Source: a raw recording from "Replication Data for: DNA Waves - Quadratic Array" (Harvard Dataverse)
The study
Cell-free polymer biophysics. Purified, stained DNA solutions are driven by pressure through a microfluidic channel with a square array of fixed micropillars and filmed. Recordings vary DNA length (1 to about 166 kbp), concentration, buffer and pressure.

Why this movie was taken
It is one recording of that series, not chosen for what it shows, and may be uneventful. Phage lambda DNA (48.5 kbp), 400 ng/µL, 5x TE with beta-mercaptoethanol (inferred 3%), nominal 100 mbar; when pressure was switched on or off is unknown. Widefield fluorescence, 10x, one grey channel: DNA-bound dye (YOYO-1 per the paper). Brightness roughly follows local DNA amount and illumination; pillars (pitch about 18 µm) and walls are dark. Single molecules are not resolved. Field: mid-array (inferred), about 1.60 µm/pixel (inferred). 225 frames, 42.1 ms apart, 18.27 to 27.70 s of a 60 s recording; exposure 19 ms, pairs of raw frames averaged. Contrast is fixed within this movie (gamma 0.8), not comparable with others. Flow direction along the channel is not recorded, and fluid can pass several pillars between frames, so apparent motion may mislead.

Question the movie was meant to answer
How is DNA fluorescence distributed across the pillar array under this driving pressure, and does the distribution change over time?

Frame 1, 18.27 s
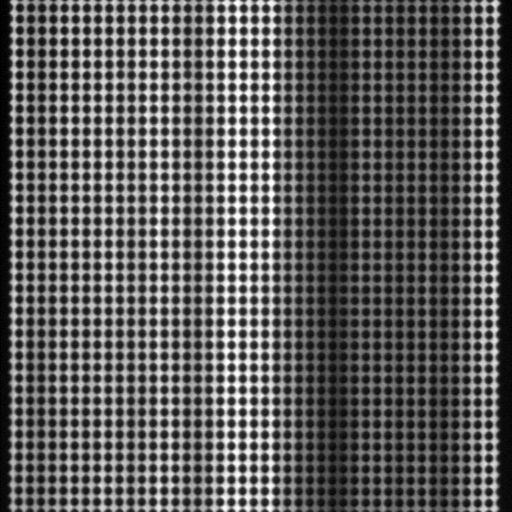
The system is a crowded solution of lambda DNA being pushed through a square forest of fixed pillars, with no cells or enzymes involved. Each 48.5-kbp molecule is a flexible chain, roughly 16 µm long when stretched but a coil about a micrometre across at rest. At 400 ng/µL, by the usual estimates, the coils overlap several-fold, so the solution should behave as a viscoelastic fluid. Flow between pillars can stretch chains faster than they relax, and the stored elastic stress can then push back on the flow. The experiment probes whether the DNA stays evenly spread under these conditions or becomes redistributed.

Here the DNA is already distributed very unevenly. A DNA-rich lane about five pillar columns wide runs parallel to the side walls through the whole field, falling off steeply on one flank into a depleted lane. Beyond that the DNA stays sparse, recovering near the far wall, while the other half of the channel holds an intermediate, faintly streaked level. Such sharp contrasts are unlikely to come from illumination alone. Lanes along the channel axis suggest streams carrying different amounts of DNA side by side, probably shaped by elastic effects or inherited from upstream. One frame cannot distinguish these, or show whether the lanes are stable.

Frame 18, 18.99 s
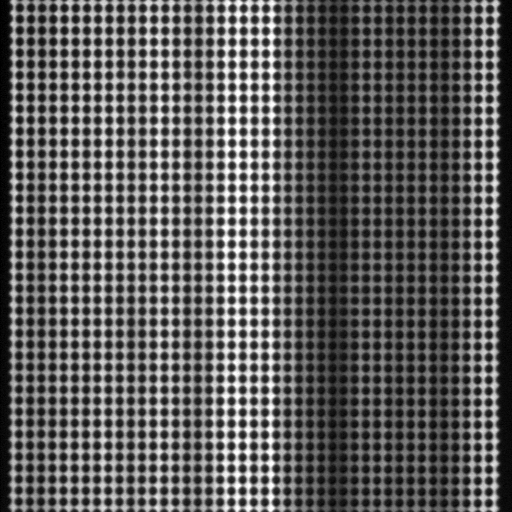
The DNA solution is flowing along the pillar columns while its side-by-side lanes stay in place. Slightly richer and poorer patches, a few per cent in DNA content and several pillars long, all travel toward the same end of the channel at about 0.2 mm/s, so in these 0.7 s they pass roughly eight pillars. The patches move at nearly the same rate in every lane, so the whole width is flowing, and their motion probably reports the speed of the DNA-carrying solution.

The rich lane, its steep flank and the depleted lane keep their pillar columns, with no broad wave crossing the field. Dilute lambda DNA diffuses at roughly half a square micrometre per second, and crowded coils more slowly, so diffusion would spread a boundary by only about a micrometre in this time. Steady streams fed from upstream and elastically sustained lanes would look alike so far.

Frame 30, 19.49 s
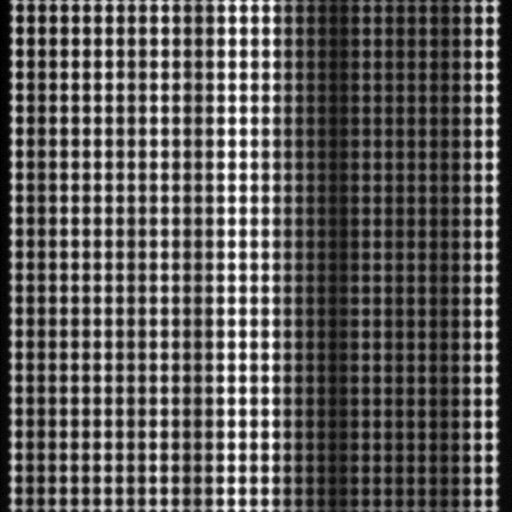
Flow keeps carrying DNA along the columns without reorganising the lanes. The rich lane, its steep flank and the depleted lane stay in the same pillar columns, and the sparse side keeps its recovery toward the far wall. The faint variations along the streaks are moving patches: they advance at about 0.2 mm/s, or half a pillar spacing per frame, covering about six pillars in this half second.

The field is roughly 0.8 mm long, so a patch needs about three and a half to four seconds to cross it. Only part of the DNA first in view has left after 1.2 s, and the lanes' persistence so far does not yet test what maintains them. Fresh solution must keep entering in the same side-by-side arrangement if they are to last, either because it is supplied that way or because elastic stresses have sorted it upstream.

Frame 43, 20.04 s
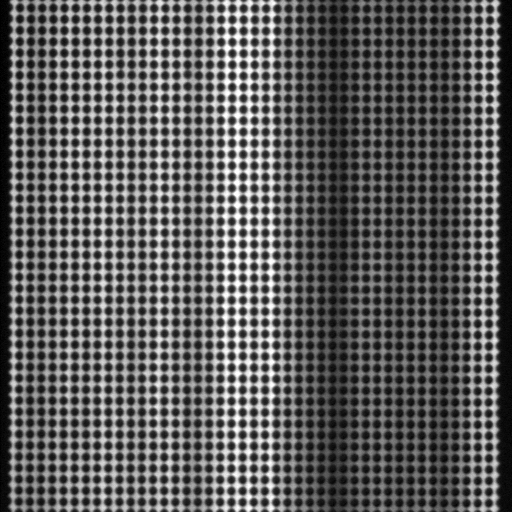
The DNA streams keep the same arrangement as the solution flows on for another half second. The rich lane, its steep flank, the depleted lane and the recovery toward the far wall stay in their pillar columns, and richer and poorer patches move along them at about 0.2 mm/s. A slight gain on the flank is still too small to separate from passing patches.

The relaxation time of lambda DNA in a similar 400 µg/mL, 5x TE solution has been measured as about 1.4 s (PMC10893274). The lanes have held for about 1.8 s, so they have only just outlasted the chains' elastic memory. At the patch speed, a chain passes a pillar every 0.08 s or so, far faster than it can relax, and it probably remembers many pillars' worth of stretching. The dye reports how much DNA is present, not how stretched it is.

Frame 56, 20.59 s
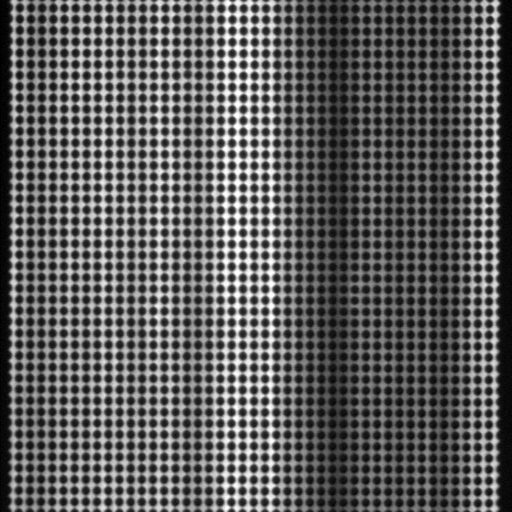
The lanes keep their order, but DNA has begun to accumulate slightly on the rich lane's flank. Averaged along the channel, the flank corridors hold about 2 to 7% more DNA than at the start, while the rich lane itself has hardly changed. The rest of the visible variation is richer and poorer patches carried along the columns at about 0.2 mm/s.

In other work, dense DNA solutions driven through square pillar arrays have formed large waves of concentration at high flow velocity (PMC10893274). No broad, coherent wave is visible here. At this speed the solution advances only about half a pillar spacing per averaged frame, so patches several pillars long are not blurred away. They are weak, and mostly confined to single corridors, unlike a wave spanning the array.

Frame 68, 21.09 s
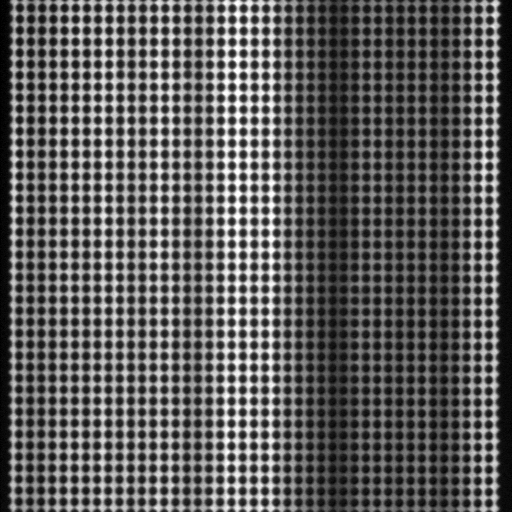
Flow continues through lanes that have kept their columns for about 2.8 s, while the flank slowly gains DNA, now about 2 to 9% above its starting level. The travelling patches have similar relative strength in rich and sparse lanes, a few per cent of the local DNA, so crowded chains do not fluctuate disproportionately here.

The lanes probably differ mechanically as well as in DNA content. Semidilute DNA becomes more viscous as concentration rises, so under the same driving pressure the depleted lane would be expected to flow faster. The patches show at most a modest difference: they travel at roughly 0.2 to 0.25 mm/s in both the rich and the depleted lane. Because the rich lane's signal is over four times the depleted lane's at nearly the same speed, it probably also transports much more DNA.

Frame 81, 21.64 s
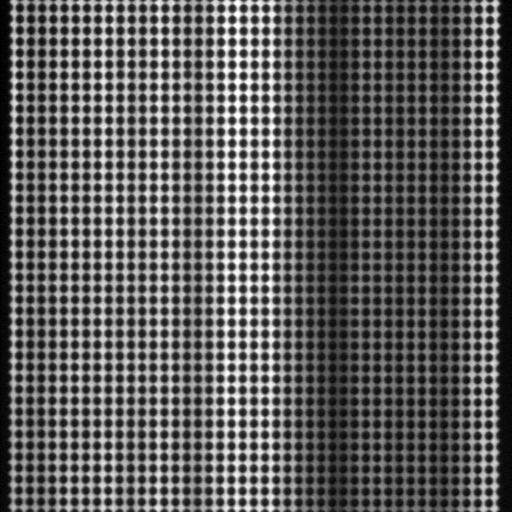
The flow keeps the lanes in order, now for about 3.4 s, while the flank gains a little more DNA, about 4 to 11% above the start. The middle of the rich lane has lost 1 or 2%, still close to the passing fluctuations. In the intermediate half, richer and poorer patches continue along their corridors in the same direction at about 0.2 mm/s.

The lattice itself probably helps preserve the lanes. Its columns run parallel to the side walls, so slow, steady flow along them should weave very little: each stream follows its own corridor between pillars and exchanges little DNA with its neighbours. The patches support this, since a rich stretch in one corridor is only weakly matched in the next. An uneven arrangement formed upstream could therefore survive passage through the array without elastic stress rebuilding it here.

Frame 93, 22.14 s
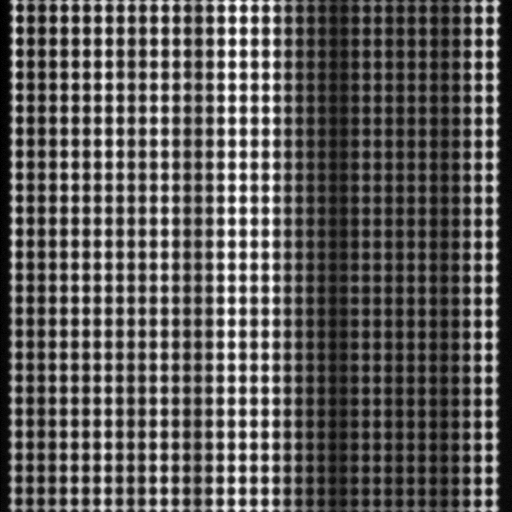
The lanes have now held for about 3.9 s, roughly the time the solution needs to cross the field, so most of the DNA in view has been replaced. Their order and columns persist in new molecules: the incoming solution is already arranged into streams. Within that order the flank keeps gaining DNA, about 5 to 13% above the start, and the rich lane has lost 1 to 3%.

The stained DNA shows no overall dimming. That fits continual renewal, because each chain spends only a few seconds under the lamp, and it means the lane changes are not bleaching: one lane gains while its neighbour loses. The gain near the flank appears sooner toward the upstream end, where patches enter, which suggests that a changing arrangement is being fed in from upstream.

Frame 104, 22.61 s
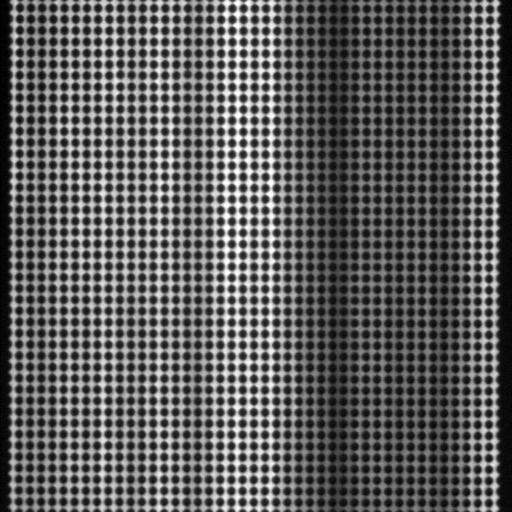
The lane contrast is slowly softening as DNA solution flows through. By about 4.3 s the flank holds some 5 to 14% more DNA than at the start and the depleted core about 7% more, while the middle of the rich lane has lost 3 or 4%. The lanes still keep their order and, broadly, their pillar columns, and patches continue past at about 0.2 mm/s.

The rich and depleted lanes lie next to each other, which raises the possibility that chains once moved from one to the other. In theory, polymer stress can drive chains across a flow and produce bands of different concentration, with diffusion opposing them (PMC6473764). If that happened upstream, the softening could mean the balance is shifting there. However, the movie does not show the lanes forming, and unequal streams entering side by side could look the same, so this remains a guess.

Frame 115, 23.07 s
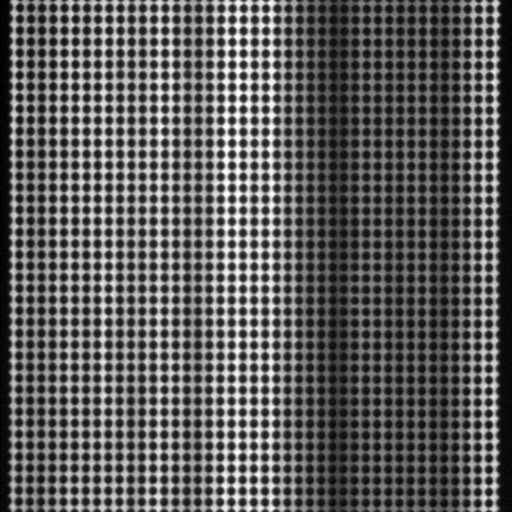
Flow is now especially clear in one corridor of the intermediate half, eight or nine columns from the side wall. A stretch about 8% richer in DNA and some ten pillars long has entered from the upstream end and is moving along the corridor. Because it keeps its identity while advancing, it is probably a slug of DNA-rich solution carried by the flow. Diffusion is far too slow to move DNA this fast, and lamp flicker would affect all lanes together.

The broad lanes remain in order after about 4.8 s, but they are still softening: the flank holds about 7 to 17% more DNA than at the start, while the middle of the rich lane has lost about 4%. Flow along the columns therefore coexists with a slower change across them. The patches do not by themselves say what holds the lanes in place.

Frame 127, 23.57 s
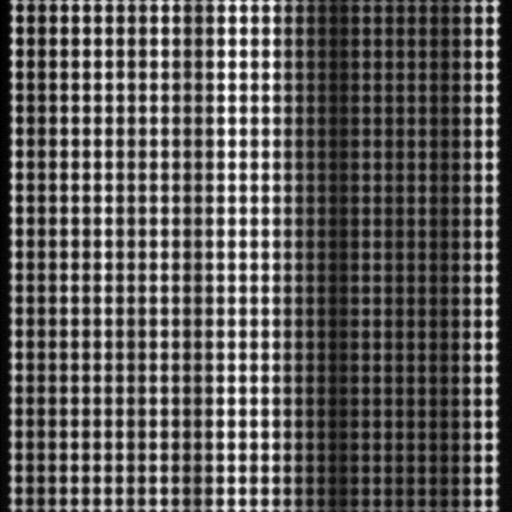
The DNA-rich slug in the intermediate half moves down its corridor, advancing about eight pillars in this half second to reach mid-field. It stays about 8 or 9% richer than that corridor's average. This fits the solution carrying it at roughly 0.2 to 0.3 mm/s, in the same direction as the weaker patches elsewhere.

The slug lies mainly in a single open corridor between two pillar columns and does not spread visibly into its neighbours, so chains are carried along with little sideways exchange. A small variation in DNA supplied from upstream could therefore enrich one corridor without disturbing the others. It does not show what maintains the much stronger lanes. These keep their order at about 5.3 s, though the flank has gained about 9 to 19% and the rich lane has lost 2 to 6% since the start.

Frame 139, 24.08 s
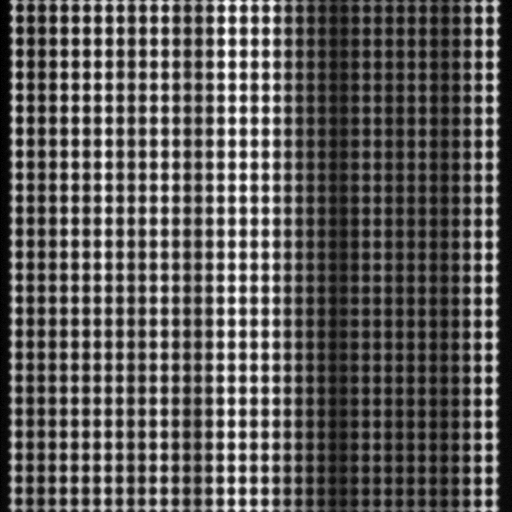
The rich slug keeps moving along its single corridor, another seven or eight pillars in this half second, while the solution behind it arrives about 4 or 5% poorer than the corridor's average. The supply entering this corridor is therefore uneven in time. Other corridors carry their own weaker patches at similar speed.

The slug's coherence says something about transport. The field is about 45 pillars long, and at this speed DNA takes roughly three and a half seconds to cross it. Over more than a second the slug has neither broken up nor leaked noticeably sideways, so mixing between corridors is slow compared with transport along them. The broad lanes, about 5.8 s old in this view, keep their columns but continue to soften: the flank is about 10 to 20% above its first level.

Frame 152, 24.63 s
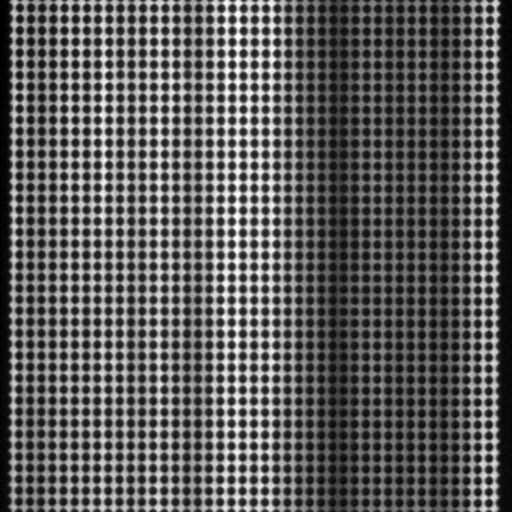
The rich slug approaches the downstream end of its corridor, still about 9% above that corridor's average, with a poorer stretch close behind. The broad lanes keep their order after about 6.4 s, but the rich lane's inner edge is now 5% weaker and the flank about 10 to 21% richer than at the start.

Two small sites in the intermediate half stay fixed while patches pass: the gaps beside single pillars hold less signal than their neighbours, probably because a pillar is malformed or something is lodged there. Both lie toward the downstream end, one along the slightly DNA-poor strip bordering the rich lane, the other a column or two from the slug's corridor. Such obstacles could divert chains into nearby corridors, but I see no clear wake on their downstream side. They are too small and too far downstream to explain the broad lanes, which more likely arise upstream.

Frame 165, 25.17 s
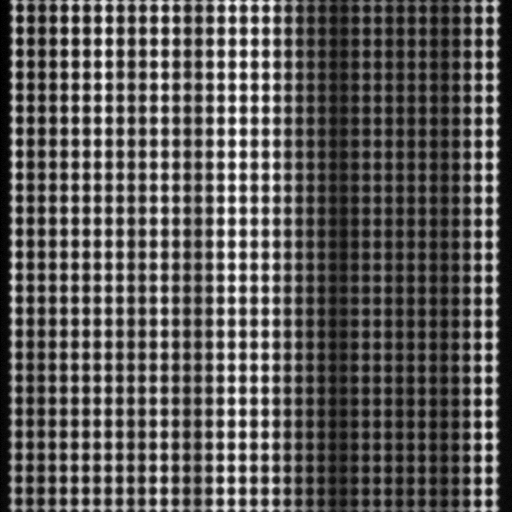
The rich slug is leaving the field at the downstream end, and a stretch 5 or 6% poorer than the corridor's average now follows it. The broad lanes keep their order after about 6.9 s while their contrast continues to soften, with the flank about 10 to 22% richer and the rich lane 3 to 8% poorer than at the start.

What persists is lopsided. The pillar lattice looks essentially the same on both sides of the channel's midline, yet DNA is sparse on one side and plentiful on the other. In other recordings of this series at other pressures, the sparse lane lies in different columns, so the visible array does not fix its place. Unequal supply from upstream could do so. Elastic stress is another candidate: in a micellar solution passing a cylinder, viscoelastic flow can become asymmetric yet steady (PMC9709659). The lopsidedness fits either cause.

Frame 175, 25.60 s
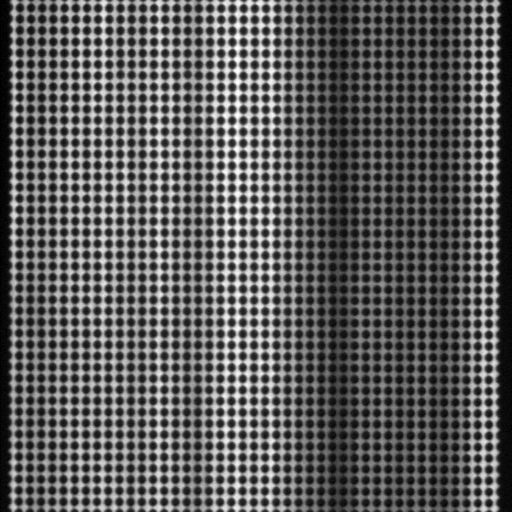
DNA keeps building up on the rich lane's flank as flow continues. About 7.3 s after the first frame, the flank corridors hold roughly 10 to 25% more DNA than at the start, the depleted core about 10% more, and the rich lane 4 to 9% less. The recovery at the far wall is unchanged within a few per cent. In the intermediate half, the end of the rich slug is passing out of view.

The flank I have called steep is really graded: DNA content falls over about five columns, roughly 90 µm, and recovers partly over only one or two columns on the depleted lane's other side. Diffusion would need hours to smooth a boundary across 90 µm, so it explains neither the slope nor its change within seconds. The chains probably arrive already graded, and that gradient is shifting upstream. Some signal remains in the depleted lane, so chains are thinned out there, not excluded.

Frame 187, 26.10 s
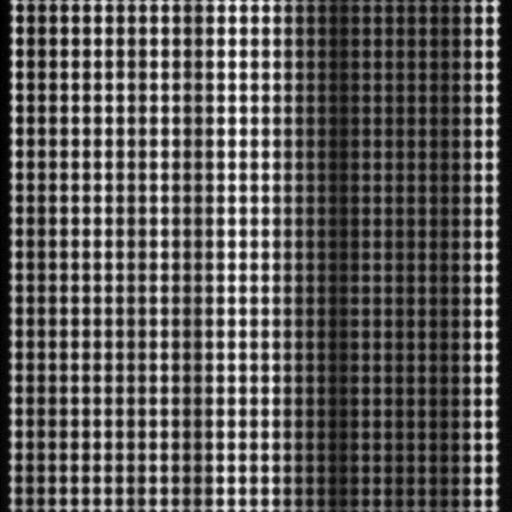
The lanes keep their order after about 7.8 s, but their softening is not the same all along the field. Around the start of this interval the rich lane had lost roughly 9% near the upstream end and only about 4% near the downstream end. Such changes move along the lanes in the flow direction, at a pace close to that of the small patches. They therefore seem to enter with the solution.

If chains were instead migrating sideways mainly within this field, the lanes should narrow or widen progressively on the way downstream, and the change should be strongest there. I see no clear sign of that: each lane keeps about the same columns and width along some 45 pillars. Any sorting or unsorting of chains into rich and poor streams thus happens mostly upstream, or is too slow to show over 0.8 mm.

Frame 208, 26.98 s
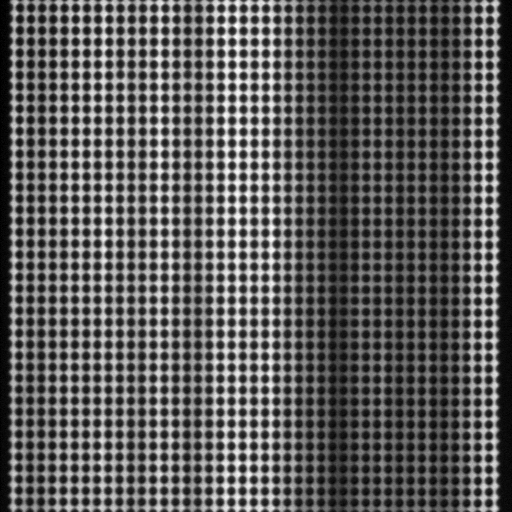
DNA continues to shift in content between lanes over these 0.9 s without changing their order. After about 8.7 s the flank's inner corridors have gained up to about 30% and the rich lane has lost 6 to 10%. In the narrow corridor of the intermediate half, alternating richer and poorer stretches keep moving downstream.

The recovery at the far wall is really a narrow wall-side stream: DNA content rises abruptly over the last two or three columns, and has stayed within 1 or 2% throughout. In open channels, flow can push flexible chains away from walls, leaving a depleted layer usually only micrometres thick. Any such layer would be hard to see here, and it evidently does not set the broader pattern, since DNA on this side is most plentiful beside the wall. Patches there move at about 0.2 mm/s, much like those in the sparse region, so slower wall flow is unlikely to explain the stream; supply from upstream is simpler.

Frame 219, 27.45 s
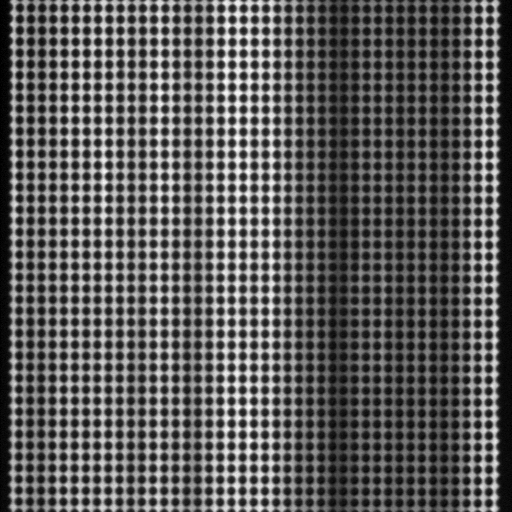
Flow keeps renewing the DNA, and its lanes have kept their order for about 9.2 s, more than twice the time the solution needs to cross the field. In the intermediate half, a stretch about 5% richer than the narrow corridor's average moves downstream by about five pillars in this half second.

So far, the DNA is distributed very unevenly across the channel and much more evenly along it. The pattern persists but is not steady: the flank has gained about 8 to 31% since the start and the rich lane has lost 6 to 10%, with the change leading at the upstream end. I see no broad travelling waves of the kind dense DNA can form in such arrays. Slowly changing unequal supply from upstream is probably the simplest explanation, though elastic sorting before this field remains possible. Filming the inlet, and stopping and restarting the pressure, would help separate these.

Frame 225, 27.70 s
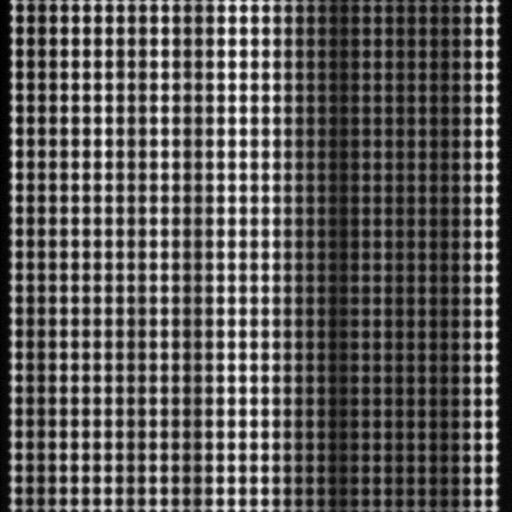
Flow carries the narrow streak's richest stretch about three pillars downstream in this last quarter second, which again gives about 0.2 mm/s. The lanes keep their order to the end of the 9.4 s excerpt, but softened: the rich lane holds about 8% less DNA than at the start, its flank about 8 to 32% more and the depleted core about 14% more.

Long-lived lanes need not mean relaxed chains. At 0.2 mm/s a chain passes a pillar about every 0.08 s, and with the 1.4 s relaxation time measured for a similar solution (PMC10893274) the Deborah number is roughly twenty, enough to stretch crowded lambda DNA. It is still below the values near 100 or more at which waves appeared in arrays of triangular pillars (PMC10603618), which fits their absence here. How the lanes formed, and whether they last through the rest of the 60 s recording, remains unknown.

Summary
Crowded lambda DNA coils overlap several-fold at 400 ng/µL, making a viscoelastic fluid. The solution flows along the pillar columns throughout: richer and poorer patches, a few per cent in strength, all travel one way at about 0.2 to 0.25 mm/s in every lane. A chain therefore passes a pillar about every 0.08 s, much faster than the 1.4 s relaxation time measured for a similar solution (PMC10893274), so elastic stretching is likely. No broad travelling wave is visible.

From 18.27 s the DNA forms lanes parallel to the walls: an intermediate half, a rich lane about five columns wide, a graded flank, a depleted lane, a sparse region and a richer wall-side stream. The order persists to 27.70 s, more than twice the time the solution needs to cross the field, so new DNA keeps arriving in the same arrangement. The lanes nevertheless soften: the rich lane loses about 8% of its signal, the flank gains about 8 to 32% and the depleted core about 14%.

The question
DNA fluorescence is strongly uneven across the array, with over fourfold contrast between the richest and poorest corridors, and nearly even along it. It changes on two time scales. Small patches pass through within seconds, and the lane contrast drifts slowly over the 9.4 s, moving the flank's lower edge by roughly one column toward the depleted lane. The channel's total fluorescence falls by only about 1.4%, so bleaching cannot explain the gains and losses in neighbouring lanes.

The movie answers both parts for this excerpt, although illumination was not calibrated. One recording without known pressure timing cannot show that this pressure causes the pattern.

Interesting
First, the flank gains DNA as the rich lane weakens, far faster than diffusion allows. The changes tend to appear at the upstream end first and move down the field at about the patch speed, which favours a changing arrangement fed from upstream over sideways transport within the field. I am sure of the change and moderately sure of its upstream origin. Filming at the inlet and column-averaged profiles over the full 60 s would test it.

Second, the lanes are lopsided although the array looks symmetric, and other recordings of the series place their lanes in different columns. I am sure of the asymmetry; it could reflect unequal supply or a one-sided elastic flow state upstream. Reversing the flow, reloading and testing short DNA would help separate these.

Third, patches stay in single corridors as they travel. One slug about 9% richer than its corridor's average entered the intermediate half near 22.2 s and left near 25.6 s without visibly spreading sideways. I am confident of the motion; that it equals the fluid speed is probable. Patches in the 25 mbar recording move the same way at about 90 µm/s, as expected for slower flow. Tracer beads would test it.

